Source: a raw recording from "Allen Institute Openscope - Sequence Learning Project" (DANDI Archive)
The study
Head-fixed mice on a running wheel passively watch three 2 s greyscale natural movie clips (A, B, C) while a multi-plane two-photon microscope images four visual cortical areas at two depths each. Random-order sessions come before and after training sessions with 50 min of fixed A-B-C, then 20 min of random order. It asks whether cortical neurons come to predict a learned sequence, and whether this is common to several areas.

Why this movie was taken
One of many recordings, not chosen for its content; it may be uneventful. Training session, A-B-C repeats 365-375 of 500, no earlier training on record, 36 min in. Awake female mouse 703102, 134 days, Cux2-CreERT2;Camk2a-tTA;Ai93: GCaMP6f in upper-layer excitatory neurons, brighter when a cell fires. V1, 143 µm deep. Left: fluorescence, fixed contrast. Right: same field, dF/F against each pixel's clip median, 0% (black) to +66% (white); flickering speckle is noise. 142 frames, 0-59.32 s, about 0.42 s each (4 raw frames averaged), motion-corrected, smoothed; 1.21 µm/pixel. At 0 s clip B is on; then C 0.8, A 2.8, B 4.8 s, repeating about every 6 s; last onset B 58.9 s. Running throughout: 3 s means 39-68 cm/s.

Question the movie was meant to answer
Which cells, if any, change in fluorescence during the repeated sequence, when, and is there any relation to particular clips or to running?

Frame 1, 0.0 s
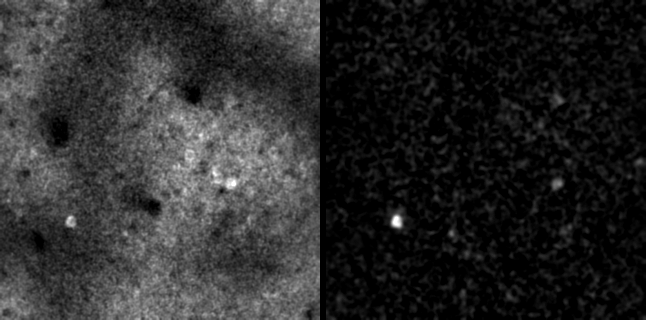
This is upper layer 2/3 of V1, where Cux2-lineage excitatory neurons receive visual drive from layer 4 and local neighbours, along with feedback and neuromodulatory input that changes with running. When such a cell spikes, calcium enters through voltage-gated channels and binds GCaMP6f; the signal rises within tens to hundreds of milliseconds and fades over roughly a second or less, so each flash marks recent firing, most visibly bursts. In this mouse line, imaged over a wide field, single spikes are mostly missed [PMC8060029], so dark cells are not necessarily silent. The indicator is largely kept out of the nucleus, so the few resolvable somata look like rings within a diffuse glow of dendrites, axons and out-of-focus cells. Blood vessels contain no indicator, leaving compact dark holes where they cross the plane, and the broad dim bands are probably shadows of pial vessels above.

After more than 360 repeats, the experiment asks whether firing follows the current clip, anticipates the next one, or tracks running.

About 1.2 s into clip B, activity is sparse, as is typical of layer 2/3. One isolated neuron near the left-hand vessels is far above its own median, so it has probably just fired a burst. A second, within the small bright cluster on the opposite side, is modestly raised. The rest of the field carries only a faint diffuse lift, about 5% above its median and probably neuropil, despite fast running. One frame cannot tie either cell to B.

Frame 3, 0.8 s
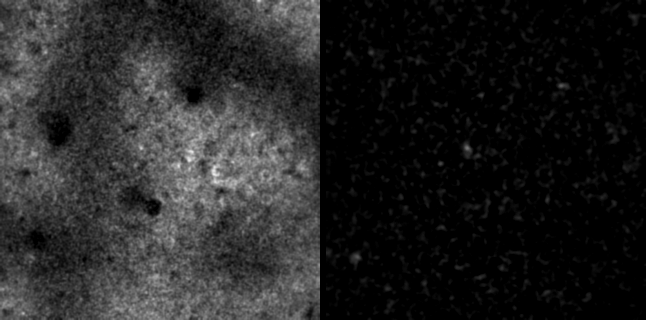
The active set turns over within a second as clip B ends. The isolated neuron drops to a faint trace by 0.4 s and reaches baseline by 0.8 s, which fits one brief burst followed by calcium clearance and fast GCaMP6f decay. As it fades, two other neurons flare together at 0.4 s, one below the lower-left vessel and one near the edge of the shadowed band beyond the upper-central vessel. Both are nearly gone at 0.8 s, so they probably fired late in B. A weak spot near the centre is already faint at 0.4 s and slightly stronger at 0.8 s, so its rise began before C; that is too small to call anticipation.

The cluster cell also fades to baseline and almost disappears from the raw image. The surrounding structure keeps its pattern, with no measurable movement, so this loss most likely reports less firing in a cell whose resting fluorescence is dim.

The neuropil between the cells dims as well, from about 5% above its median at 0 s to 4% below at 0.8 s. Synaptic and axonal activity across the patch has therefore probably ebbed by the time C begins, and no field-wide rise marks C's onset yet.

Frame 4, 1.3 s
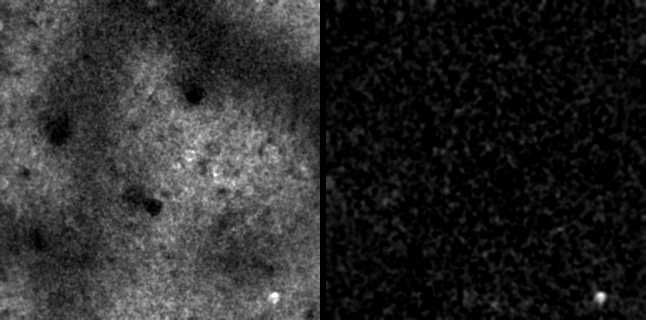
Roughly half a second into clip C, one layer 2/3 neuron near the lower-right corner goes from no detectable signal to the strongest in the field, about 50% above its median, within a single frame. A rise that steep, confined to one soma-sized spot and bright in the raw image too, most likely reports a burst of spikes. The surrounding structure is unchanged, so the cell has not simply moved into focus.

V1 neurons usually respond within about 100 ms of a stimulus, so this cell may be driven by an image feature early in C rather than by the switch itself. Spontaneous or running-related firing would look the same on one trial; a C-locked cell should flare again near 7.3 s.

The central spot and the late-B neuron are back at or near baseline. The central cell's weak activity therefore did not continue into C, and somatic firing stays sparse. The neuropil does respond, however: it swings from about 4% below its median to 4% above across the field, probably reporting incoming axons and subthreshold-driven dendrites as C's first images arrive, ahead of most visible somatic bursts.

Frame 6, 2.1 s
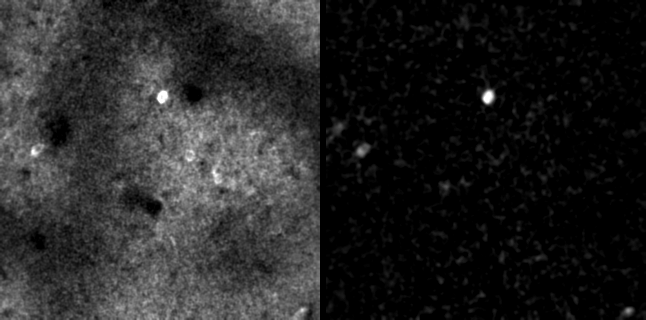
Firing passes to different layer 2/3 neurons as clip C continues. The cell that flared early in C is down to a trace by 1.7 s and at baseline by 2.1 s, which fits one brief burst. A neighbour at the lower-right edge of the field peaks at 1.7 s and is already fading.

About 1.3 s into C, a neuron beside the upper-central vessel jumps from baseline at 1.7 s to near the +66% display limit. It was already a faint ring at 1.3 s, so the cell was in the plane and strong spiking explains the jump. A neuron just below the uppermost left-hand vessel rises more slowly over both frames, suggesting a few spikes spread over time. It lies almost 100 µm from the cell active at 0 s in B, so the two clips are so far engaging different neurons. A second left-margin cell begins to rise weakly beside it.

This succession could reflect cells tuned to different moments of C, but running or spontaneous firing remains possible. The test is recurrence near 8.1 s.

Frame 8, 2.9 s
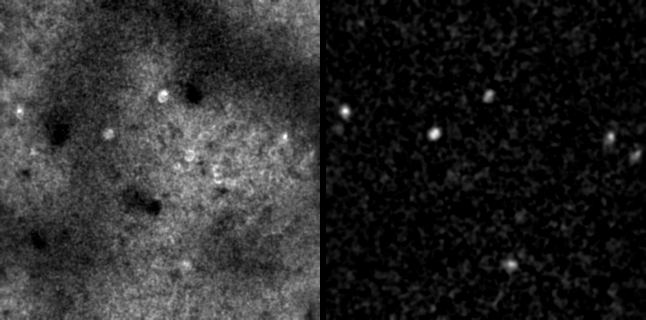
The switch from C to A coincides with the broadest recruitment so far. At 2.9 s, about 0.1 s after A's onset, at least four layer 2/3 neurons rise together from baseline: the strongest between the left-hand and upper-central vessels, others at the left margin, right edge and lower centre. Their scattered positions fit a common feedforward drive reaching cells with different receptive fields, from A's first images or, since cortical latency and indicator rise take time, from the last images of C. The neuropil lifts with them, from about 6% below its median to 4% above, probably reporting synaptic input and axonal firing.

One neuron near the right edge was already active at 2.5 s, so its firing began late in C. That could be anticipation, but a late-C feature is an equally good explanation.

The upper-central neuron stays at the display limit through 2.5 s before dropping, suggesting sustained spiking rather than a single brief burst, while the slow riser beside the left-hand vessel returns to baseline. A response tied to this switch should recur near 8.9 s.

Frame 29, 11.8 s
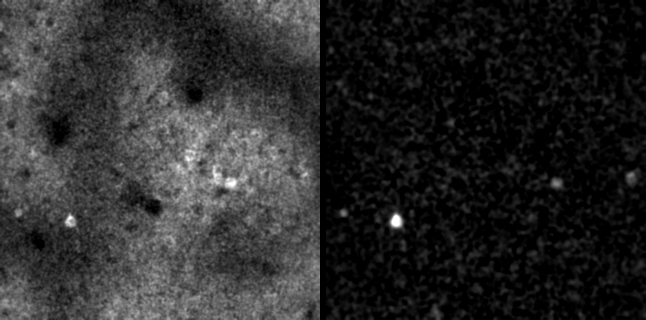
The sequence is now driving a repeatable order of firing in layer 2/3. Early in C the lower-right neuron bursts again from 7.2 to 8.0 s, as it did at 1.3 s, so that flare now looks tied to C. The upper-central neuron rises at 8.0 s and reaches the display limit at 8.4 s, the late-C phase of its first burst. At A's next onset, 8.8 s, it is joined by the neuron between the left-hand and upper-central vessels, the lower-centre cell and a right-edge cell, as at 2.9 s, and the left-margin cell peaks by 9.3 s. Such phase-locking under continuous running favours a clip-driven cause over running or chance. The group is dark at 8.4 s and already bright at the onset, so its spiking may start with C's last images, in anticipation, or at A's first images.

Other neurons then fire as A proceeds, and by 10.5 s the population is nearly silent, with the neuropil also low.

The B cells form a sequence too. The lower-left-margin cell flares just after B's onset at 5.0 s, the cluster cell and the neuron beside the lower-left vessel follow at 5.5-5.9 s, and the same order returns at 10.9-11.8 s. At 11.8 s, 1 s into B, the vessel-side neuron bursts while the cluster cell is modestly raised, resembling the 0 s pair at nearly the same phase.

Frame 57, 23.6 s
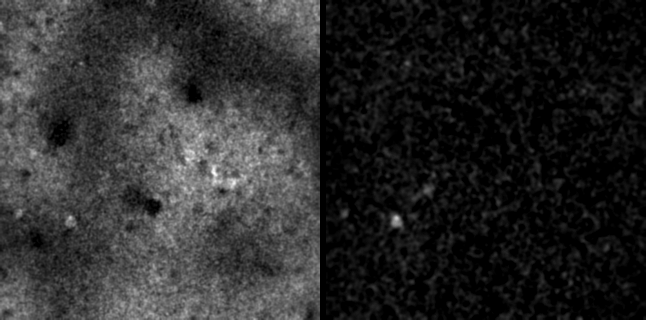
The same order of firing recurs two cycles on, so a layer 2/3 sequence tied to the movie now looks secure for several neurons. The lower-right neuron fires again early in C, at 13.5 and 19.4 s, making four C's in a row. Just before A, at 20.6 s, the upper-central neuron is again at the display limit and a right-edge cell is active, as late in the first C. By 21.0 s the neuron between the left-hand and upper-central vessels, the left-margin cell and the lower-centre cell have strengthened. Some were already faintly raised at 20.6 s, but 0.4 s averaging is too coarse to separate late-C drive, anticipation and A's first images.

A different lower-right neuron bursts at 21.5 s, about 0.7 s into A, then the population and neuropil go quiet late in A, as at 10.5 s, probably because those images drive few cells here.

After B begins, the lower-left-margin cell flares at 23.1 s and the neuron beside the lower-left vessel follows at 23.6 s. The latter is weaker than at 11.8 s, perhaps still rising or varying between trials, and the cluster cell is not clearly raised. Continuous running alone would not produce this timing.

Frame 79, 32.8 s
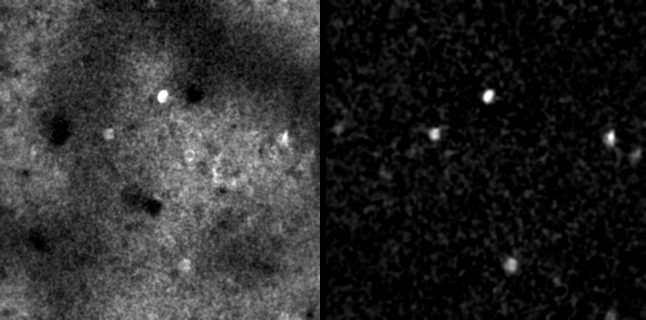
Layer 2/3 has run through much of its sequence again, and the late-C group now separates into steps. At 24.0 s the neuron beside the lower-left vessel climbs to the display limit, so its weaker signal at 23.6 s was still on the rise. In the next B, at 29.9 s, it and the cluster cell are again at the limit together, then fade over about 0.8 s. The cluster cell stays low in the first of these B's and saturates in the second, so its drive is less dependable.

The lower-right C neuron bursts for a fifth time at 25.2-26.1 s but stays at baseline through the C that opens at 30.8 s. That cell is C-linked, with occasional failures. At 32.4 s the upper-central neuron jumps from baseline to the display limit, about 0.4 s before A, best explained by a late-C image feature. Only by 32.8 s do the neuron between the left-hand and upper-central vessels, the lower-centre cell and a right-edge cell brighten clearly. That frame lies at the C-to-A switch; a faint lower-centre rise at 32.4 s hints at drive before A, but anticipation would look the same in a fixed sequence.

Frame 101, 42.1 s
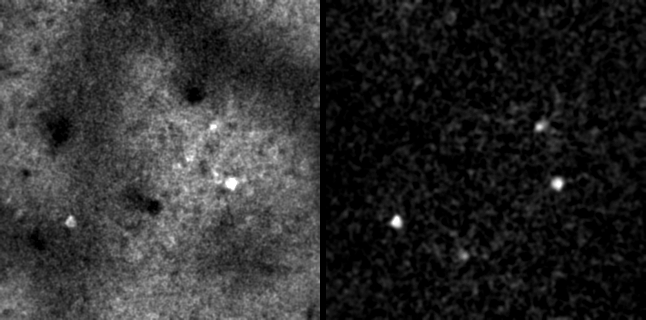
The sequence-locked firing carries on, with clear differences between repeats. In the A that starts at 32.8 s, a lower-right neuron stays near the display limit from 33.2 to 34.5 s, an unusually long response that outlasts the early-A group. In the next A it is weak or absent, so its firing is much less dependable than its neighbour's. At 39.1 s the upper-central neuron is still bright while a cell near the lower-right corner bursts. By 39.5 s that neighbour peaks, about 0.65 s into A, the same phase as the 21.5 s burst, which supports a repeatable A-linked response. Somata and neuropil are then almost silent by 40.4 s despite sustained running.

The lower-left-margin cell is weakly active early in A too, at 39.1 s. It reappears around B's onset and peaks at 41.2 s, so on this trial at least it is not strictly B-selective. At 41.7 s the neuron beside the lower-left vessel and the cluster cell burst together. By 42.1 s the cluster cell is starting to fade as a neuron above it rises. The neuropil has swung from about 8% below its median at 40.4 s to 8% above, probably with renewed synaptic input and axonal firing.

The lower-right C neuron misses a second C in a row at 36.8-38.8 s.

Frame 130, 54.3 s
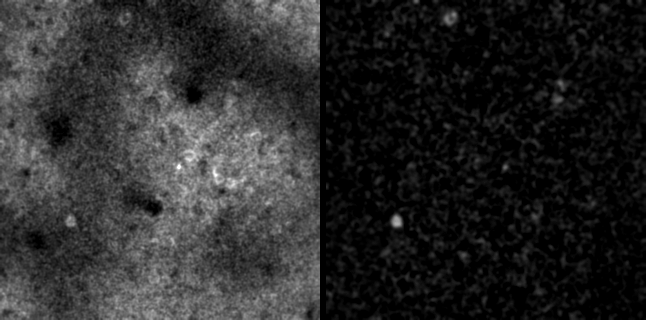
The layer 2/3 sequence persists, with dependable and undependable members. The lower-right C neuron is back after its two misses, bursting at 43.3 s and again from 49.2 to 50.1 s. About 0.4 s into A, at 51.3 s, scattered neurons are active, but most fade by 51.7 s. A separate group brightens at 52.2 s, including two neighbours near the left margin, so A drives successive ensembles before the near-silence at 52.6 s. Neuropil is low from 51.7 to 53.0 s and rises to about 12% above its median by 53.9 s, most likely as local synaptic input and axonal firing return with B.

The lower-left-margin cell flares at 53.0 s, close to B's onset, and is fading by 53.4 s. The neighbours that fired during A are separate somata, and this cell itself is dark in early A here, so its weak A response at 39.1 s was an exception and B's onset is its dependable drive. The neuron beside the lower-left vessel bursts at 53.9 s, again about 1 s into B, and is fading at 54.3 s. Its usual partner in the cluster shows no clear rise, so their pairing probably reflects shared visual drive with trial-to-trial variability. Running continues throughout, so it cannot alone set these separate times, though it may modulate response strength.

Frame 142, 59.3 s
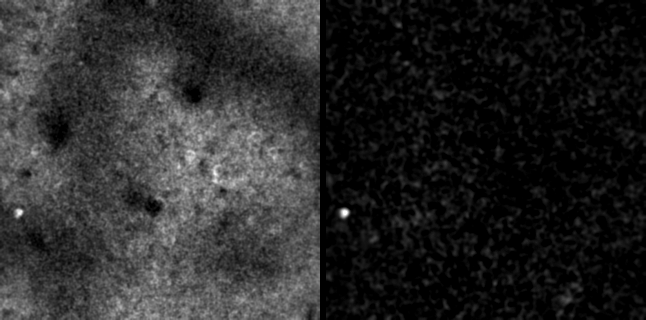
Layer 2/3 ends the recording by replaying its ordered sequence through another C-A-B stretch. The lower-right C neuron leads, bursting from 55.1 to 56.4 s. The upper-central neuron is at the display limit by 56.4 s, about 0.5 s before A. At 56.8 s the neuron between the left-hand and upper-central vessels, the lower-centre cell and right-edge cells join it. That frame is too close to the switch to separate late-C drive, anticipation and A's first images.

A then drives successive groups. The left-margin and lower-right cells are bright at 57.2 s, one of the latter persisting at 57.6 s, and two neighbours near the left margin follow at 58.1 s, as at 52.2 s. Somata and neuropil are almost silent by 58.5 s.

The lower-left-margin cell appears around B's onset at 58.9 s and is brighter at 59.3 s. It is a different soma from the 58.1 s neighbours beside it, so B's onset has now recruited it again without an early-A response.

Clip phase predicts firing better than running, which never stops; within this fixed order, learned prediction cannot be told apart from visual drive.

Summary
Upper-layer V1 neurons combine visual drive with feedback and running-related input, and GCaMP6f brightens as their spikes admit calcium. Over ten A-B-C cycles, a sparse set fired in a largely repeatable order. A lower-right neuron burst in the first half of C in eight of ten cycles (1.3, 7.6, 13.5, 19.4, 25.7, 43.3, 49.6, 55.5 s), missing two in a row (30.8-38.8 s). The upper-central neuron began firing about 1.2-1.6 s into C in every cycle (2.1, 8.0-8.4, 14.3, 20.2, 26.1, 32.4, 38.3, 44.2, 50.1-50.5, 56.4 s) and stayed bright for roughly 1 s. Near the switch to A, a scattered group joined it (2.9, 8.8, 20.6-21.0, 32.8, 56.8 s), followed by other cells during A. Few somata were active late in A, and at 10.5, 40.4, 52.6 and 58.5 s almost none. The lower-left-margin neuron fired near B's onset in all ten cycles (for example 5.0, 23.1, 41.2, 53.0, 59.3 s), with one weak early-A response (39.1 s), and the neuron beside the lower-left vessel about 1 s into every B (0, 5.9, 11.8, 17.7, 24.0, 29.9, 35.8, 41.7, 48.0, 53.9 s). The neuropil followed the clips as well, lowest late in A (about 6% below its median on average) and highest in mid-B (about 7% above).

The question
Largely answered for timing. Several neurons change in step with the clips: the lower-right cell early in C, the upper-central cell late in C, a scattered group around the C-to-A switch (2.9, 32.8, 56.8 s), the lower-left-margin cell around B's onset, and the vessel-side neuron in B. Running never stopped, so it cannot by itself explain this timing. Across this narrow range of speeds, activity with the clip rhythm removed showed no clear relation to running. A fixed order cannot separate late-C images from anticipation of A. Another recording of this field helps (rec_16015778: same mouse two weeks later, standing still, random order). A neuron matching the upper-central cell by its place beside the vessel fired late in all seven C clips seen through to the end, whether A, B, C or grey followed, and not after other stimuli. Late-C images therefore drive it without running or a predictable next clip. For the group at the switch, the cause remains open.

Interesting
First, the upper-central neuron responds in ten of ten cycles, but its bright period and tail vary. Reliable visual drive with variable gain could explain this; in other V1 recordings, responses to repeated movies are also brief episodes with stable timing and changeable strength, there across weeks [PMC8397750]. I am confident of the reliability, less so of the cause, because the display saturates. The imaged plane shows no measurable shift. Unclipped traces regressed on running speed and pupil size would test it.

Second, two B-responsive neurons are only loosely paired. The vessel-side neuron fires in every B, while its cluster partner reaches the display limit or close to it in some (5.5, 29.4-29.9, 35.8, 41.7 s), is modest in others (0, 11.8, 48.0 s) and shows almost nothing in the rest (17.7, 24.0, 53.9 s). Shared tuning with independent variability is plausible (moderate confidence); trial-by-trial correlations, corrected for motion and neuropil, would test it.

Third, the neuropil and the somata do not peak together. Most bright somata appear around A's first 0.4 s, when the neuropil is only slightly raised, whereas the neuropil peaks in mid-B with fewer bright cells. Both are low late in A, though a few cells still fire then in some cycles (28.6, 34.5 s). The neuropil may follow inputs or out-of-focus cells that differ from the visible somata; weak images, inhibition or adaptation could explain the late-A low. The rhythm recurs, but its cause is a guess. Comparing it with movie contrast, A in random order, and interneuron imaging could separate these.

